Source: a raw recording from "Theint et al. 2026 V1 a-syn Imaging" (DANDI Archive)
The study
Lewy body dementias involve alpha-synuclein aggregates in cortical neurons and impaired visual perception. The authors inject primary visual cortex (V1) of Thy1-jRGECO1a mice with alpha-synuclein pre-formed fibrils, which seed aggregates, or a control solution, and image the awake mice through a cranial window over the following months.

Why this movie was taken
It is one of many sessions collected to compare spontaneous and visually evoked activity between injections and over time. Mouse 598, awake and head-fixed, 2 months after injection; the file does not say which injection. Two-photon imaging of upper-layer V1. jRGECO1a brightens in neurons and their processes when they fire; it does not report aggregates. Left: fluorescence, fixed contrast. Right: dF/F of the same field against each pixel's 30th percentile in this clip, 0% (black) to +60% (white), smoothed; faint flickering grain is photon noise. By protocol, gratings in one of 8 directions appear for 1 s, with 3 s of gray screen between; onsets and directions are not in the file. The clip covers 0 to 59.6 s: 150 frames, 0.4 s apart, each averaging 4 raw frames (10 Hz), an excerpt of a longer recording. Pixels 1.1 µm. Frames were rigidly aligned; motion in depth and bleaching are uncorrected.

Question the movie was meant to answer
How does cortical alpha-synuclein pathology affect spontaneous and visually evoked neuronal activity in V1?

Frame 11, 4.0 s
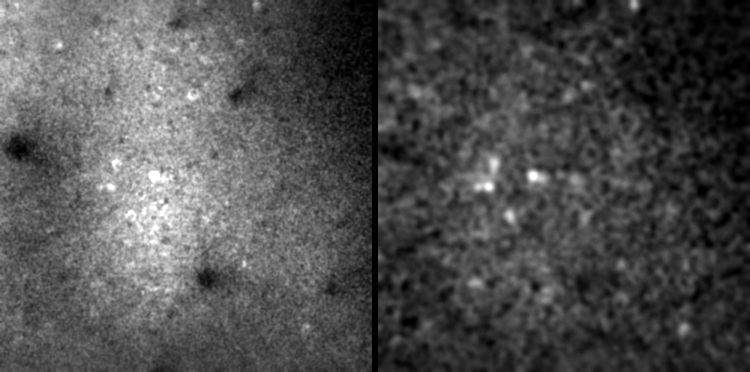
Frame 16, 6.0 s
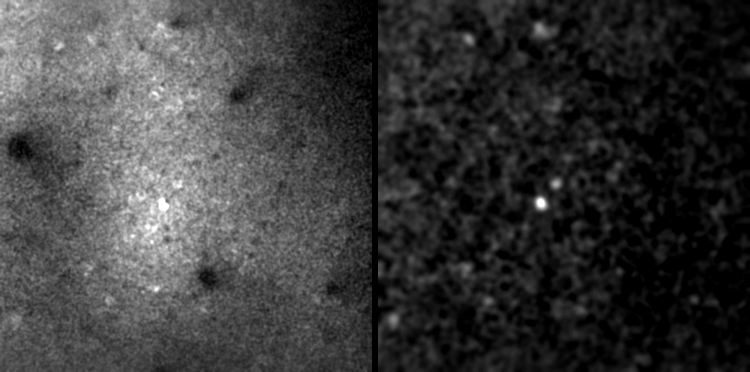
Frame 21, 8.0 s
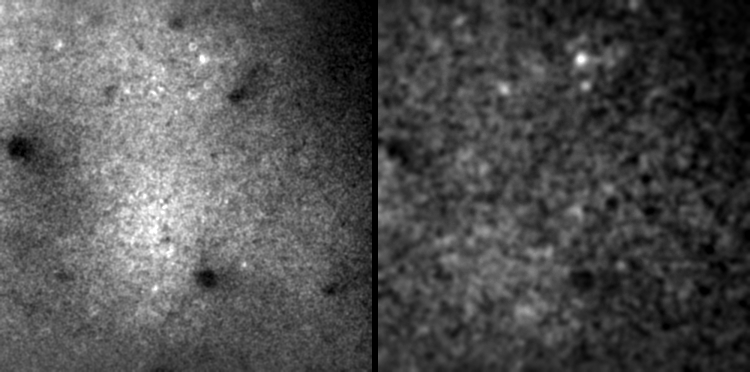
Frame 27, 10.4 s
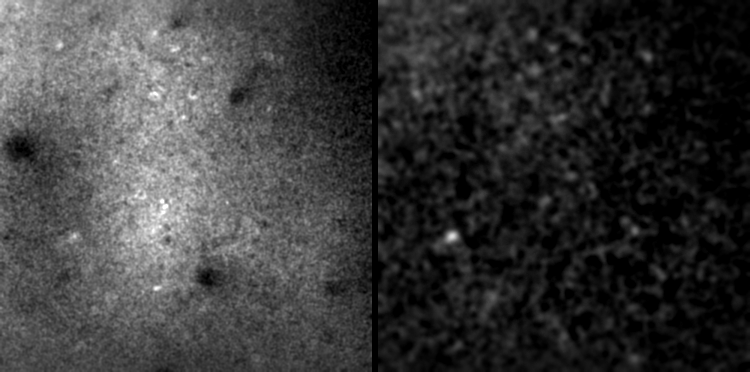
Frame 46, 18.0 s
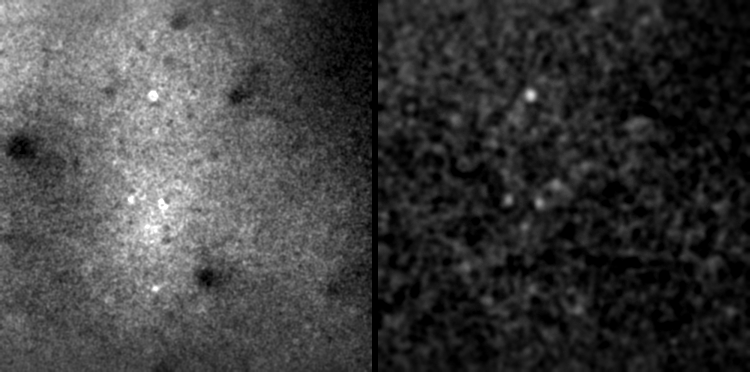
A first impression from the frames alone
A central pair fires late in the gray-to-grating cycle, just before neuropil peaks, in changing combinations. Frames: the two sites are active together at 8.4 s and 40.8 s, and at 4.0 s with the right one weaker. The right site is active without the left at 11.6 s, and the left without the right at 32.0 s. These times fall close to multiples of 4 s and lead the following neuropil peak by about 0.4 to 2 s. The pair is quiet at the peaks themselves. Somata to the left join at 4.0 and 11.6 s, and one of those sites is active again at 20.4 s, so a small group may recur. Inference: the cells could be suppressed by the grating and released in the gray interval, could respond to an earlier stimulus phase than the bulk neuropil does, or could be anticipating a perfectly regular stimulus. Separate firing of the two cells argues against one unresolved source. The third option would be the most interesting, because altered temporal expectation is a plausible but untested effect of cortical synuclein pathology.

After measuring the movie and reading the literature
Two neighbouring cells fire before the neuropil peak
Of two neighbouring visual-cortex cells, one tends to brighten about a second and a half before the tissue-wide peak that recurs every 4 seconds, but 13 of 24 rhythm-modulated cells in this view lead that peak too, so this is most likely ordinary visual activity whose timing against the missing stimulus cannot be read from the file.

The decisive test cannot be run: grating onsets and directions are not in the file, so nothing here shows firing before the grating.

What is seen is partly as the first reader described. Two adjacent neurons appear as separate bright rings. The five named frames hold: both cells active at 4.0, 8.4 and 40.8 s, right at 11.6 s, left at 32.0 s, all above the 0.13 that quiet spots rarely exceed. The field brightens every 4 s, peaking at about 1.2 s in the cycle. The left cell's eight events start about 1.6 s before that peak (p = 0.03, stable over thresholds, uncorrected for selection). The right cell's eight do not show a reliable preference (p = 0.16), and one falls in the trough at 6.4 s. So the timing claim holds for one of the two cells. Six events were omitted from the first list. The group to the left is not fixed: three of three neighbours join at 4.0 s, one at 11.6 s, another at 20.4 s.

The main correction is that the left cell is not special. Of 48 somata, 24 are modulated at 4 s and 13 of these lead the peak by 1.0-1.5 s. Blank spots often pass the same test because neuropil subtraction leaves a residue (73 of 300), but only 11 of those 73 fall in that window (p = 0.0003). By event onsets, 12 of 28 somata are locked and 7 lead by 0.7-1.6 s. The same mouse a month earlier shows a weaker early excess (15 of 49 against 10 of 70 blank, p = 0.04). Mouse 627 has 4 of 40, mouse 308 only 2 of 8 (not significant). The 5-month session shows no rhythm, nor does the black-screen movie.

I infer ordinary stimulus-locked responses: the 1-1.5 s spacing roughly fits a 1-s grating, early cells near onset and neuropil peaking late or at offset. Against this, brightness rises only at 0.8 s, and pooled soma activity did not repeat between movie halves. Release from suppression during gray and a chance preference remain plausible.

Expectation is least likely. Pre-stimulus ramping occurs in mouse V1 at baseline, unchanged by training (PMC10849505), and in visual area PM of naive mice under random intervals, read as relaxation rather than prediction (PMC13496207). Nothing here tests synuclein: the injection is unknown, and the source paper could not be opened. Averaging to 0.4 s cannot create the lead, but a 60-s excerpt with about eight events per cell leaves chance open.

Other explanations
1. Grating-suppressed cells recovering in gray, or late/OFF responses (about 27%). For: both cells are low at the neuropil peak and rise through 2.8-3.6 s; suppressed ramp-up cells are a common published class. Against: part of the low is made by subtracting neuropil; L shows discrete events, not a plain ramp; epoch unknown.
2. Weak or chance phase preference, picked after looking (about 24%, more likely for R). For: R onset p = 0.16 with events at phases 2.4 and 2.8 s; L's p = 0.03 is uncorrected; 73 of 300 blank spots pass the trace test; halves do not repeat in the pooled soma fold. Against: L holds over six thresholds and two centres; 12 of 28 somata are onset-locked where about 1.4 are expected.
3. Temporal expectation (about 3%). For: L precedes the neuropil peak in a regular sequence. Against: no onset log, omission or jitter; published tests favour relaxation over prediction.
4. Crosstalk or screen-light leak (about 1%). Against: separate rings, separate firing; 4-s change is about 13% of brightness both in two vessel centres and their surrounds. Against this dismissal: a small additive term remains in the fit, and uncorrected depth motion could contribute to the uniform whole-field changes.

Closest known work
Nearest: PMC13496207 (opened at passages), two-photon L2/3 imaging with regular and irregular audiovisual stimuli. Same: cells rising before the next stimulus alongside stimulus-activated cells; 17-24% of excitatory neurons in visual area PM were stimulus-inhibited ramp-up cells in the three main paradigms, also in naive mice with random intervals, arguing against prediction. Differs: area PM and parietal cortex, 0.2-s stimuli, no synuclein.
PMC10849505 (opened at passages): mouse V1 L2/3, grating sequences with 800 ms gray. Same: a population ramps toward the end of gray, at baseline, unchanged by training. Differs: trained sequences, shorter gray, no pathology.
PMC5519560 (opened at passages): grating responses of V1 neuropil and somata; says too strong a contamination correction prolongs the apparent delay of the response peak.
PMC8643497 (search results only): cortical circuit dysfunction after synuclein seeding.
Left as new: nothing beyond one unaligned example in a mouse of unknown injection.

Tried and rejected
One unresolved source: rejected. Screen-light leak: no large additive term. Strongest cycle alone: removed, modulation persists. Neuropil subtraction: weights 0, 0.7, 1 and scaled; L's maximum near the cycle start stays, its low at 1.2 s vanishes without subtraction. Trace test alone: rejected as sufficient because blank spots often pass; blank-spot comparison and event-onset test run instead. Event threshold and centre: L stable, R never below p = 0.08. Stimulus time from raw frame numbers: phases differ between sessions (3.43, 3.71, 3.52, 0.70 s), no common onset assigned.
Processing: 4-frame averaging limits timing to 0.4 s, so it cannot create a 1-s lead but blurs onset order. The 60-s excerpt gives 15 cycles and about 8 events per cell, so chance is a real risk, and one cannot see the rest of the 150-s session. Single-plane imaging cannot separate depth motion from whole-field brightening. The dF/F baseline display was not used; traces came from the fluorescence panel, whose clipping (0.06% of pixels) lowers peak amplitudes.

